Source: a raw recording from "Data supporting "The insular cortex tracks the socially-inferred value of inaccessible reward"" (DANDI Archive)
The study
Male mice learned that a cue predicts a chocolate milkshake. On separate days they got the cue with the reward out of reach while three, one or no other mice could get it; a touch and pain test followed each session. The authors ask how the insula represents a reward only others can reach, and whether exclusion changes responses to pain.

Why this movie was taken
It is one of many routine recordings, not chosen for what it shows, and may be uneventful. Awake wild-type C57BL/6J male Cage20-M1 (intermediate rank) is tested after a tone-only control session (no mouse could reach the milkshake). A one-photon miniscope images anterior insular cortex through a GRIN lens; GCaMP7f brightens when neurons are active. Left: fluorescence. Right: dF/F of the same field against each pixel's 25th percentile in this clip, -7.9% (black) to +69.6% (white). The 59.7 s clip starts 11.2 min into a 21 min recording; 200 frames, about 0.3 s apart, each averaging 3 raw frames. Pinprick logged at 14.8 s (may be approximate). Stored motion-corrected, 8-bit and apparently spatially filtered: dF/F is only relative, and dark halos may be artefacts. No bleaching correction by us; scale unrecorded; view may be rotated or mirrored.

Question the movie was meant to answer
Does activity in the imaged insular field change around a pinprick, and if so where and when?

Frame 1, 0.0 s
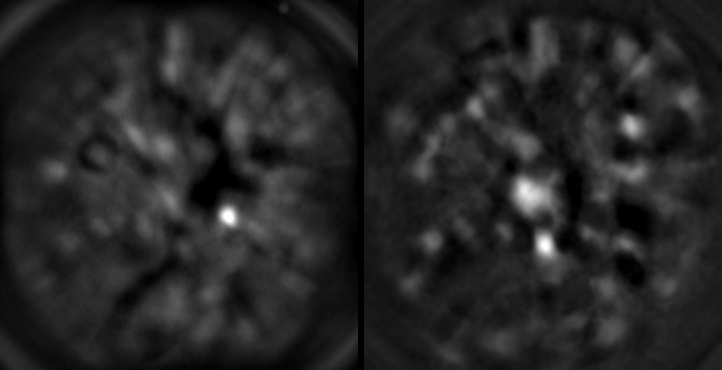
The anterior insula combines taste, visceral and bodily signals with motivational state, and in other work its neurons respond to noxious stimuli. Here its neurons carry GCaMP7f: when a cell fires, calcium enters through voltage-gated channels, binds the sensor and brightens it. The sensor rises within a fraction of a second and decays more slowly, so each bright patch summarises recent spiking. One-photon light also gathers signal from out-of-focus cells and neuropil, so a broad patch may not be a single neuron. The dark branching gap is probably blood vessels, where haemoglobin absorbs light and there are no labelled cells.

The pinprick should excite skin nociceptors, whose signals reach the insula through spinal cord and thalamus; the test is whether that input changes this ongoing activity.

Almost 15 s before the logged prick, the network is already sparsely active. A broad central patch and a compact, cell-like source nearby are well above their own baselines, with weaker sources scattered around and most of the field quiet. The brightest cell in raw fluorescence, beside the vessel, is not among them: it sits near its baseline, probably from strong sensor expression or persistently high calcium. This spontaneous activity is the background against which any response must stand out.

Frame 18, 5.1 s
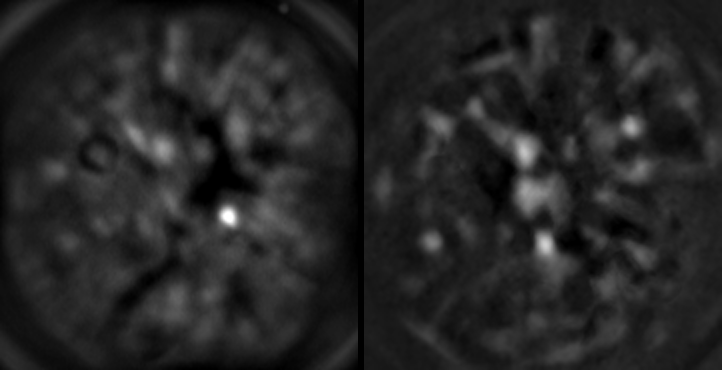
Spontaneous activity in the insula is shifting between neighbouring sources about 10 s before the logged prick. The central patch dims steadily from about 1 s onward, while a source just beside it, across a narrow dark gap, brightens from about 3 s and is now among the strongest in the field. It brightens in raw fluorescence too, so calcium is probably rising as its cells fire more.

The central patch takes several seconds to fade, longer than GCaMP7f needs to decay after a brief burst. Its neurons or neuropil are therefore probably tapering off their firing rather than stopping at once. The compact source dims only modestly, which suggests continued spiking, and another patch farther out rises by about 2 s and then weakens.

These staggered changes argue against one field-wide drive, but they do not show that one group excites or inhibits the next. A similar local rise after the prick would not, by itself, be evidence of a pain response.

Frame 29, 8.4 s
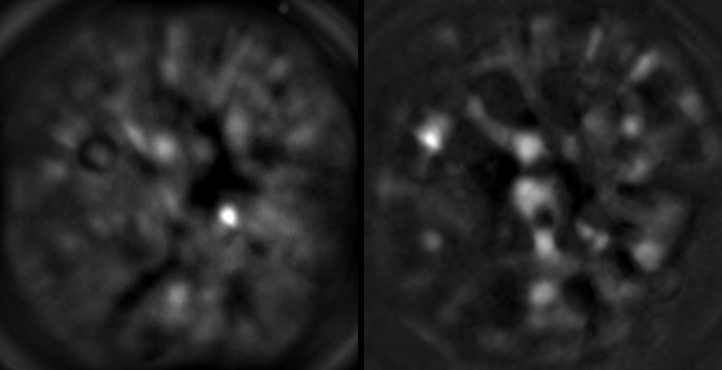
Two insular sites become active about 6 s before the logged prick, while their neighbours follow separate courses. A patch far from the vessel climbs from about 6.3 s and becomes the strongest source in dF/F by 7.8-8.4 s. A rounder, cell-sized source beyond the compact one stands out from about 6.6 s, although it has been climbing from below its baseline throughout this interval. Both brighten in raw fluorescence too, the first over about 2 s and the rounder one over more than 3 s, slower than GCaMP7f's own rise, so calcium is probably accumulating over repeated spikes, or several overlapping cells are being recruited in turn. A weaker patch near the field edge, on the far side of the vessel, also rises after about 7 s.

The compact source slowly dims. The central patch, which I read as tapering off, has instead divided: one side brightens again while the other fades, so it probably pools several sources.

If the log is accurate, skin contact cannot explain these rises. Spontaneous activity, movement or anticipation of handling could, but the images cannot separate them.

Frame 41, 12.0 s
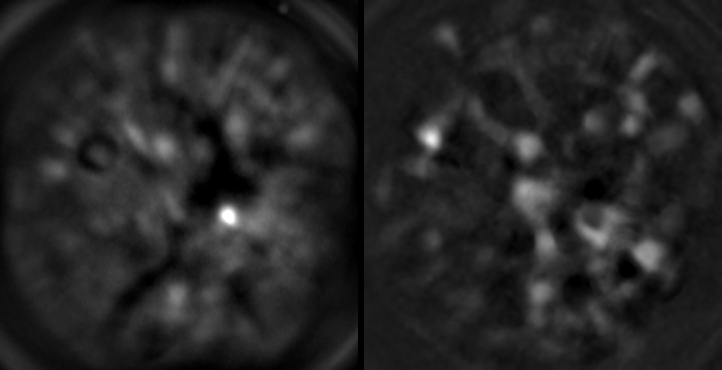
The insula keeps redistributing its activity in the last few seconds before the logged prick. The patch near the field edge, on the far side of the vessel, strengthens until about 9.6 s and then eases by roughly a fifth by 12.0 s, which suggests a bout of firing that tapers rather than a sustained plateau. A small source in an outlying corner emerges by about 10.8 s. Meanwhile the rounder source that appeared at 6.6 s holds until nearly 11 s and then fades, as the compact source and the central patch also dim, so calcium is being cleared and firing probably declines. The strongest patch narrows but stays bright, so part of its source probably remains active.

A crescent strengthens around the brightest raw cell, becoming a partial ring by 11.4-12.0 s, while the cell's centre rises less. Neighbouring cells or neuropil could produce this, but so could a slight focus change of such a bright cell, so I would not count it as firing.

These opposing changes still leave an unsettled baseline for judging the prick.

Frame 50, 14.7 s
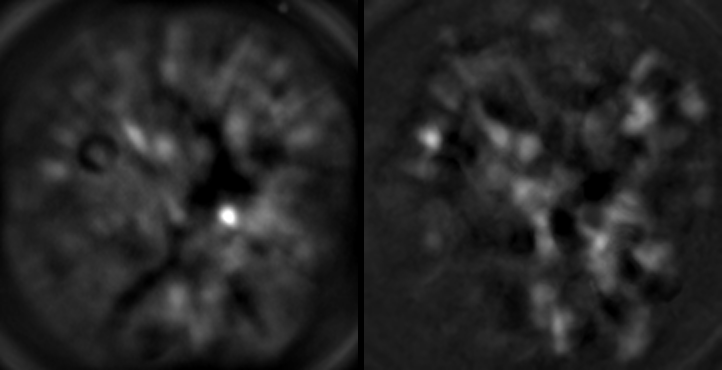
A few insular sources become more active in the last 1.5-2 s before the logged prick, at about the pace of earlier turnover. An elongated source climbs from about 13.2 s beside the one that rose at 3-5 s next to the central patch, a cluster across the vessel strengthens from 12.6 s, and two patches near the field edge emerge by 13.8 s. The elongated source also brightens clearly in raw fluorescence, so its calcium is probably rising with repeated spikes. More sources rose together near 9 s than do so here, so this is not an unusually broad recruitment.

The partial ring around the brightest raw cell gives way to a one-sided focus with a tail into adjacent tissue, which makes active neighbours or neuropil more likely than I allowed, though fine streaks and deepening dark pockets still suggest some focus change or filtering.

Other sources decline: the far-side patch, the outlying corner source and part of the central patch fade. The network is therefore still redistributing activity. If the log is exact, this precedes skin contact; arousal, movement or anticipation could contribute, but an approximate log leaves earlier contact possible.

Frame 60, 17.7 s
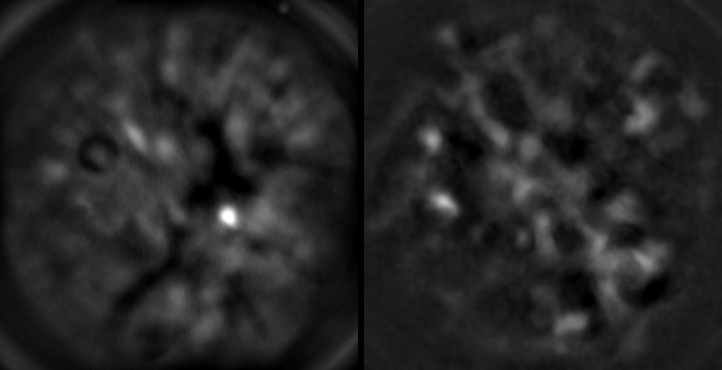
One insular source starts to brighten within a second of the logged prick, while most sources active beforehand persist or weaken, including the central patch and a patch near the field edge. The stored movie keeps its mean brightness nearly constant, as spatial filtering would, so a diffuse rise could be hidden; what can be judged is that few separate sources change.

The newcomer is a compact source on the far side of the central patch from the vessel. It is flat until 15.3 s, rises from 15.6 s and climbs steadily through 17.7 s, when it is among the strongest. In humans, nociceptive input converges on the anterior insula in under one second (PMC6127143), so a start 0.5-0.8 s after the log fits that window, although several sources begin to rise in any few seconds here and one could do so by coincidence. Firing itself is uncertain: the raw image there shows a thin, wavy edge rather than a rounded cell, yet the brightening is far larger than a small sideways shift would make. A small spot beside the vessel also begins to brighten at about 17.4 s.

The vessel gap narrows slightly by the end, a faint band briefly reaches the field margin at 15.6-16.5 s, and sources across the vessel change shape. A focus change, possibly from a flinch, could contribute, so I would not yet call the new source a pain response.

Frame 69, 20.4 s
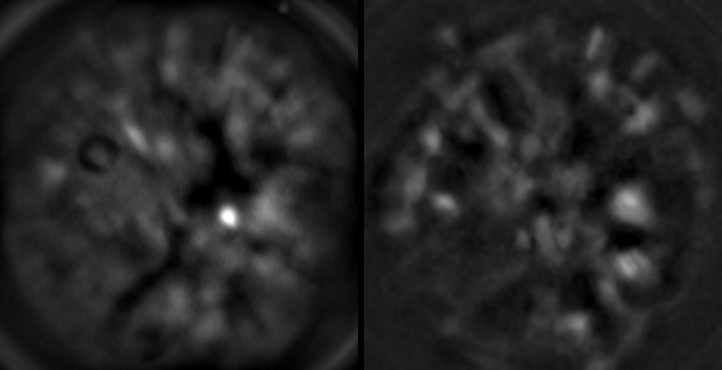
Activity in the insula passes from one site to another 3-5.6 s after the logged prick, and distant sites start to join at the end. The compact source that began near 15.6 s peaks at about 18 s as the strongest in the field, then loses about two-fifths of its signal by 20.4 s as the wavy raw edge beneath it fades. A broad patch across the vessel, next to the brightest raw cell, stays flat until about 19 s and then climbs to become the strongest source by 20.4 s. The same tissue brightens in raw fluorescence, so calcium is probably building through repeated spikes or recruitment of overlapping cells. Its neighbour contracts from a streaky band into a compact patch; the dark pocket between them may be partly a filtering halo.

The small spot beside the vessel finishes its rise by 18 s and then holds, as a cell that keeps firing would. Central activity declines. From 19.8 to 20.4 s, weaker sources appear near two separate margins and another brightens beside the vessel, close to the brightest raw cell.

Such nearly joint onsets at separated sites suggest a shared influence such as arousal, movement or prolonged processing. They are too late for a direct nociceptive volley, and similar slow local rises occurred beforehand.

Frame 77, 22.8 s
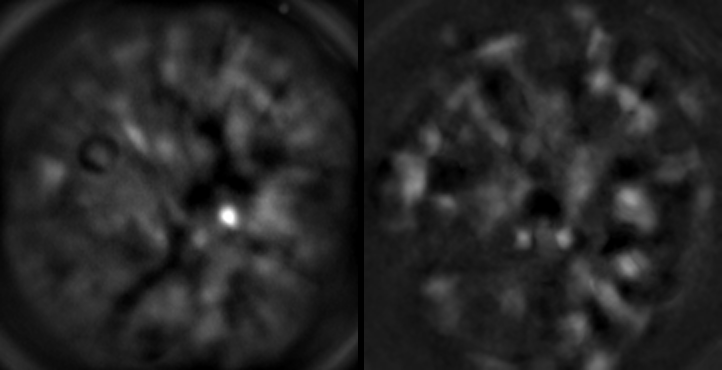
The insula recruits sources widely about 5-6.5 s after the logged prick, the broadest joint rise so far. In the 1.5 s up to 21.3 s, about a dozen of some 70 sources brighten clearly, against no more than seven in any such stretch before. They include the dominant patch across the vessel, which peaks near 21.3-21.6 s and then declines, and a patch near the opposite field edge, which climbs from about 20 s and holds from about 22 s. Both brighten in raw fluorescence too, so firing there probably rises.

Beside the vessel, close to the brightest raw cell, a compact source climbs from about 20 s, peaks near 21.6-21.9 s and slightly dims. It matches a small rounded spot in the raw image, making it one of the better candidates here for a single active cell. The spot that first brightened near 18 s, just across the narrow vessel branch, rises again by 22.8 s.

Other changes are less secure. The dF/F signal deepens into a dark pocket at one edge of the vessel and rises along part of the gap itself, which narrows again. This opposing pattern suggests refocusing or a change in vessel calibre rather than inhibition and excitation.

Shared input, arousal or movement after the prick could recruit these sites together. The delay argues against a direct volley, and bursts of similar relative size occur away from any logged stimulus in other recordings from this study.

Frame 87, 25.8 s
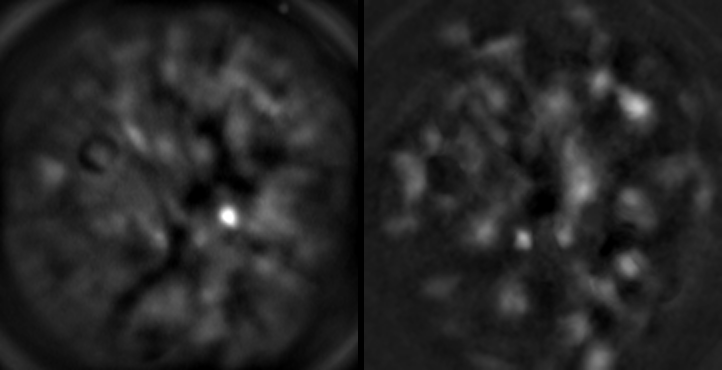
The insula hands its strongest activity to another site 9-11 s after the logged prick. A patch near the field edge, on the same side of the vessel as the fading dominant patch, strengthens from about 23.4 s, tightens, and leads by 24.9-25.8 s. The same tissue brightens in raw fluorescence, so calcium there is probably building through repeated spikes. The source beside the vessel that was rising again at 22.8 s peaks near 23.7-24.3 s, when it briefly leads the field, and then dims slightly. It matches a small raw spot and rises within about a second, so it is another candidate single cell. Weaker patches beyond it rise from about 24.9 s, while the sustained patch at the opposite margin dims.

The signal along the vessel gap jumps by 23.4 s, then persists and lengthens, as the dark area of the gap falls to roughly half of what it was at 21 s. Because the raw tissue there is dark, a small change in light becomes a large dF/F, so vessel calibre or refocusing remains as likely as neuropil activity.

After the broader recruitment near 21 s, this staggered turnover resembles the pre-prick pattern again.

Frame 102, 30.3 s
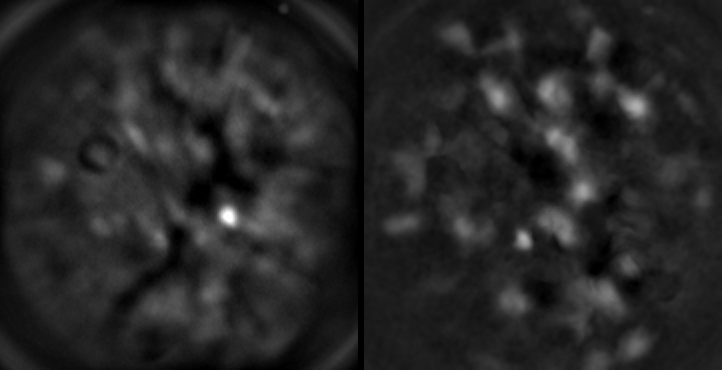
The insula recruits a scattered set of sites 12-15.5 s after the logged prick while earlier ones persist or fade, so turnover continues without a shared surge. The previous leader stays bright throughout. A patch on the opposite side of the central field, already rising at 25.8 s, peaks near 28.2-28.8 s and then eases, while its round neighbour strengthens only by 29.4-30.3 s. Smaller sources near separate margins emerge at about 28.2-28.8 s. The once-dominant patch across the vessel fades further, probably as firing falls and calcium is cleared.

The candidate cell beside the vessel dims slightly until 26.4 s, then brightens again by about 27.6 s with its raw spot and declines slowly afterwards. This is a fresh step rather than a decay, so its spiking has probably resumed in another bout.

The band along the vessel breaks into separate foci. The upper one becomes two-lobed and lies near a rounded raw cell, which makes some neuronal contribution more plausible. However, the foci change shape as the adjacent dark pocket shifts and the raw gap sharpens, so vessel calibre or a focus change still probably contributes.

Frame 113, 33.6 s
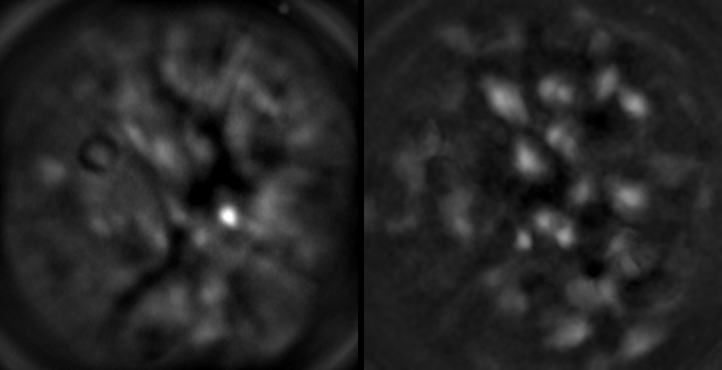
The insula activates several separated sites almost together about 17.5-19 s after the logged prick, as much of its earlier activity fades. A central source appears by 32.4 s where the dF/F had been dark, and the patch across the vessel beside the brightest raw cell, which dominated near 21 s and then faded, brightens again at the same time. Both climb through 33.6 s and brighten clearly in raw fluorescence, so calcium is probably building with repeated spikes. An elongated patch nearby strengthens from about 31.8 s, and two smaller patches emerge by 33.0 s.

Such near-coincident onsets could reflect shared input, arousal or movement, but the number of sites is close to the usual turnover, and this lag is far too long for a direct nociceptive volley.

The foci along the vessel dim as the raw gap darkens and widens, which favours vessel calibre or refocusing for part of that signal. The candidate cell beside the vessel slowly dims but remains visible, so its firing is probably tapering.

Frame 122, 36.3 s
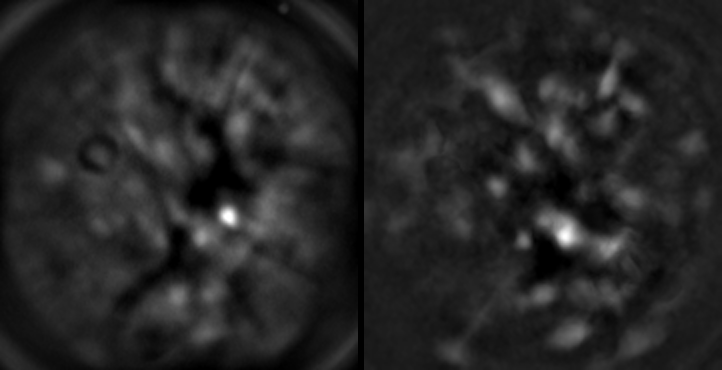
The insula concentrates its strongest activity in one compact source beside the vessel, 19-21.5 s after the logged prick. This is the candidate cell close to the brightest raw cell that first rose near 21 s; it stayed moderately bright, climbs again from about 34.2 s and stays high from 35.4 s at about twice its earlier level. The rounded raw spot beneath it brightens too, so a single cell probably fires repeatedly there, holding calcium high. The central source and the patch across the vessel that rose together at 32.4 s both fade, so their shared activation was brief.

From 35.4 s, signal appears in tissue next to the leading source and strengthens into a patch joined to it by 36.3 s. Neighbouring neurons or neuropil may be joining in, although the streaked edge and new thin lines elsewhere suggest some focus change. The dark pocket deepens along the vessel in step with the bright source, as a filtering halo would. A small round source on the other side of the vessel gap, nearer the dark ring than the candidate cell there, also emerges gradually.

Such a late, local rise still looks like ongoing turnover rather than a pain response.

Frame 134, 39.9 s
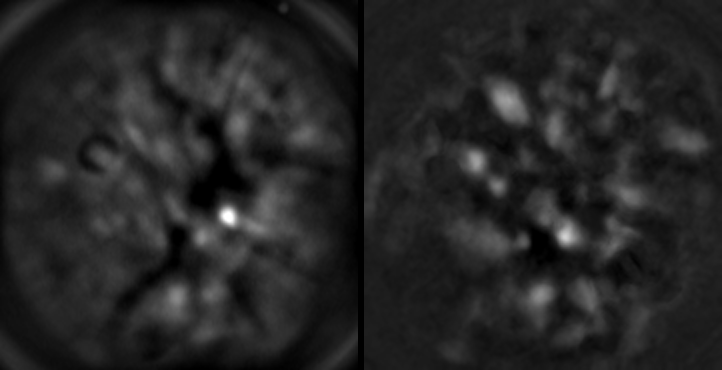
The insula's dominant source beside the vessel slowly declines 21.5-25 s after the logged prick, as activity shifts to scattered sites. This source stays near its peak until about 37.5 s, then dims gently. That is too slow for decay from one burst, so its cell probably keeps firing at a falling rate. The patch joined to it thins into streaks and partly separates, which leaves its origin in neurons, neuropil or focus unclear.

Across the vessel, a compact source emerges by 38.7 s beside the small round source and climbs through 39.9 s. It lies on the rim of a dark ring in raw fluorescence, which opens on that side as tissue there brightens. The ring itself keeps its place, and a small sideways shift would change brightness there far less than this, so a cell probably brightens beneath it. An elongated patch farther out strengthens from 38.7 s, and two broader patches, one near the field edge, follow by 39.3-39.9 s. These staggered rises again suggest local turnover rather than a shared response.

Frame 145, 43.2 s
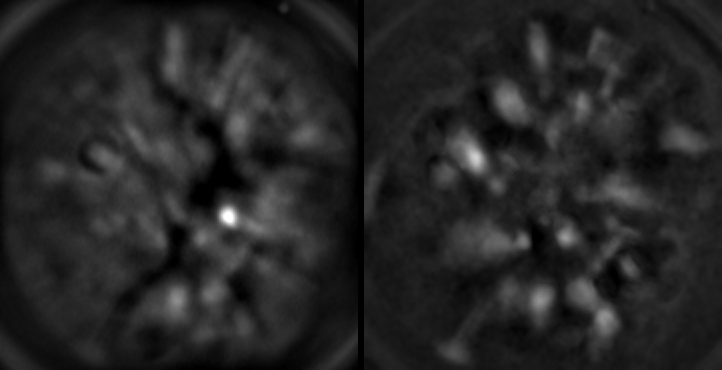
The insula's strongest activity passes to the source on the rim of the dark raw ring, 25-28.5 s after the logged prick. It leads by 41.1 s, then holds as the tissue within the ring brightens in raw fluorescence, which favours repeated firing beneath it. The ring does not move with it, so although the source elongates, a shift of tissue against the ring is unlikely to explain it. By 43.2 s a new patch begins to rise just outside the ring's other side, with a matching gain in raw fluorescence.

The former leader beside the vessel keeps dimming, and the small round source nearest the ring dims too, probably as spiking tapers. The candidate cell across the narrow vessel branch behaves differently: it steps up at about 41 s and then eases, probably in another short bout.

Two other sites join in sequence. An elongated patch near one margin appears by 41.1 s, then one near the opposite side by 42.0 s that strengthens through 43.2 s. Both brighten in raw fluorescence, so calcium is probably rising there. Angular outlines and a streak leading to an outlying spot look more like refocusing.

The staggered onsets again fit ongoing turnover, with no prick-locked response.

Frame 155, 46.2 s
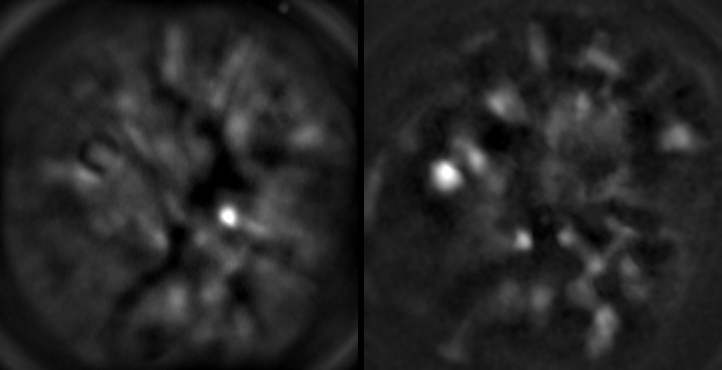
The insula's strongest activity moves to an immediate neighbour of the previous leader, 28.5-31.5 s after the logged prick. A round source just outside the dark raw ring, already rising at 43.2 s, climbs steadily, leads by about 45 s and then holds, while the elongated source on the ring dims. Its rise over about 2 s suggests calcium building over repeated spikes, and its compact shape fits a cell. Raw fluorescence gains a bright crescent along the ring's outer edge that roughly doubles, while tissue inside the ring darkens only slightly. The ring stays in place, so a sideways shift cannot account for that gain, and firing beneath it is the likelier cause.

The candidate cell beside the vessel, which stepped up near 41 s and then eased, brightens again from about 44.1 s with its raw spot, so its spiking has probably resumed. The diffuse patch beside it fades, perhaps as neuropil activity falls.

A faint, broad glow spreads through part of the central field, probably pooled neuropil or out-of-focus light. The thin, Y-shaped signal near the vessel looks more like a focus change. Turnover therefore remains local, with no shared response.

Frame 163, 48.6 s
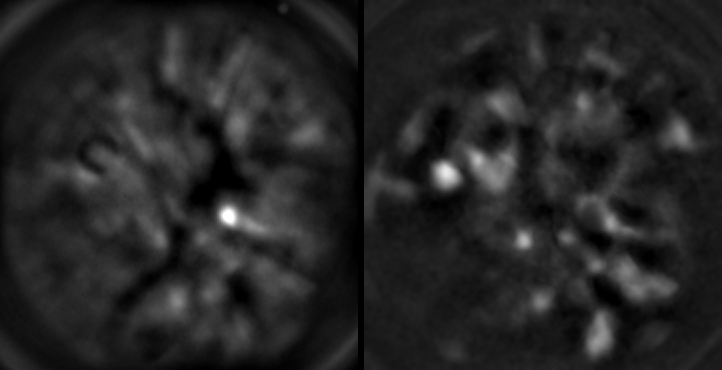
The insula keeps its recent leaders active 31.5-34 s after the logged prick, while a broad rearrangement of signal is harder to assign. The round source outside the dark raw ring stays strongest but dims slightly, and the candidate cell beside the vessel holds, so spiking probably continues at both.

From about 47.1 s, the elongated source on the ring's rim broadens into the tissue between the ring and the central field, becoming a notched, V-shaped patch by 48.3 s. Tissue beyond the brightest raw cell also strengthens into a wide patch, and raw fluorescence there rises, so neurons or neuropil may be joining in. Dark pockets deepen beside these gains, as filtering halos would, but a streak also brightens along that cell's tail as the Y-shaped signal breaks up, and a paired bright and dark band appears at the margin nearest the ring. These paired, streaked changes suggest refocusing or local tissue deformation as well as firing; the field as a whole does not shift.

The central glow thins in its middle, perhaps from the same cause. I would not read this as a delayed pain response.

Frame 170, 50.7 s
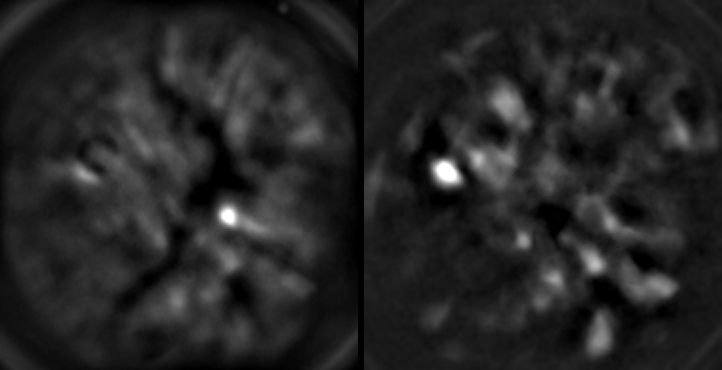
The insula's leading source fires harder again 34-36 s after the logged prick. Instead of continuing to dim, the round source outside the dark raw ring climbs from 48.9 s and returns to the top of the dF/F scale by about 50 s. The raw crescent beneath it brightens by about a third, past its earlier peak, while the ring stays in place, so renewed spiking is much more likely than a shift. The deepening dark pocket beside it fits a filtering halo around a brighter source.

Beside the vessel, a source beyond the brightest raw cell strengthens steadily with a matching raw spot, probably as calcium builds. A patch farther along the ring's side of the field also grows, and a small source emerges next to one that fades. The candidate cell across the narrow vessel branch dims, probably as its firing tapers.

A dark pocket opens along the vessel, more plausibly through vessel calibre or refocusing than inhibition. Activity remains local, with no shared surge.

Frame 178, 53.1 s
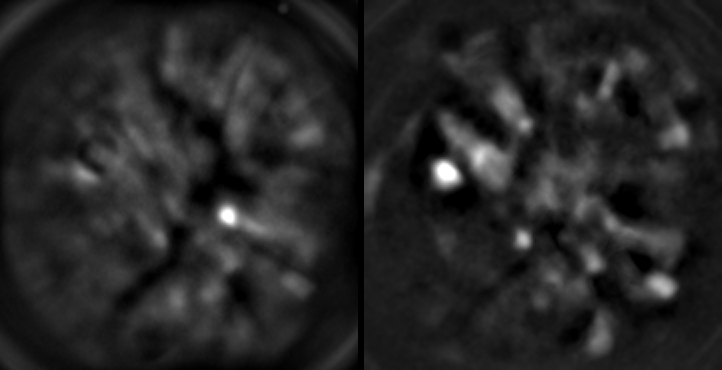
The insula begins to ease its leading source and reactivates a cell 36-38 s after the logged prick, while neighbouring activity fades. The round source outside the dark raw ring stays at the top of the dF/F scale, where clipping hides change, but its raw fluorescence peaks near 52 s and then falls slightly, so its firing is probably starting to taper. The candidate cell beside the vessel, which had been dimming, rebrightens from about 51.9 s with its raw spot, so its spiking has probably resumed again.

Two sources across the vessel from the ring decline, including the one that had been building calcium beyond the brightest raw cell. Farther out, a wide patch contracts to a compact focus as raw fluorescence there rises, which suggests activity concentrated in fewer cells.

The V-shaped patch beside the ring grows an arm along the ring's far edge from about 51.6 s. Local neurons or neuropil may contribute, but dark pockets on both sides and a brighter band at the margin suggest refocusing or filtering as well. This remains mixed local turnover, with no shared surge.

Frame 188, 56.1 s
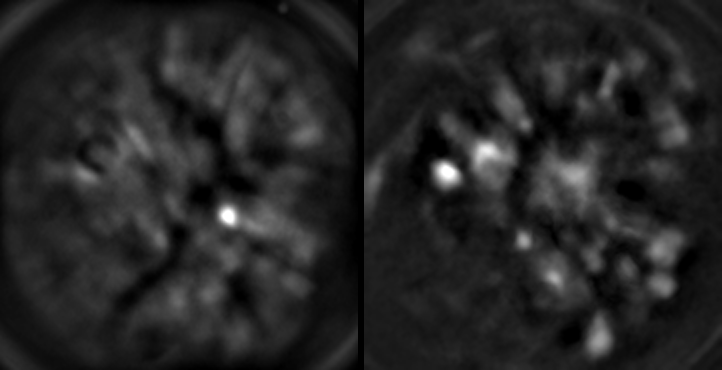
The insula's central glow strengthens 38-41 s after the logged prick, but its cause is uncertain. From about 54.0 s it brightens and gathers into a diffuse focus by 55.2-56.1 s. That focus lies over the vessel gap, where the raw darkness breaks up and its dark area shrinks by about two-fifths, so a change in vessel calibre or refocusing could uncover background light. Pooled neuropil or out-of-focus neurons may still contribute.

The small source across the vessel that emerged near 50 s, and had faded by 53.7 s, returns at 54.3 s and holds, consistent with a second bout of spiking, though no distinct raw cell confirms it. The patch beside the ring loses its arm while its part nearest the ring brightens, along with a streak beside it in raw fluorescence, so local firing is likely but a focus change may be mixed in.

The source outside the ring stays very bright in dF/F, yet its raw fluorescence keeps falling, and the candidate cell that had reactivated dims again, probably as spiking tapers in both. Beyond the brightest raw cell, the band breaks into patches. This late, mixed turnover offers no evidence of a prick-locked response.

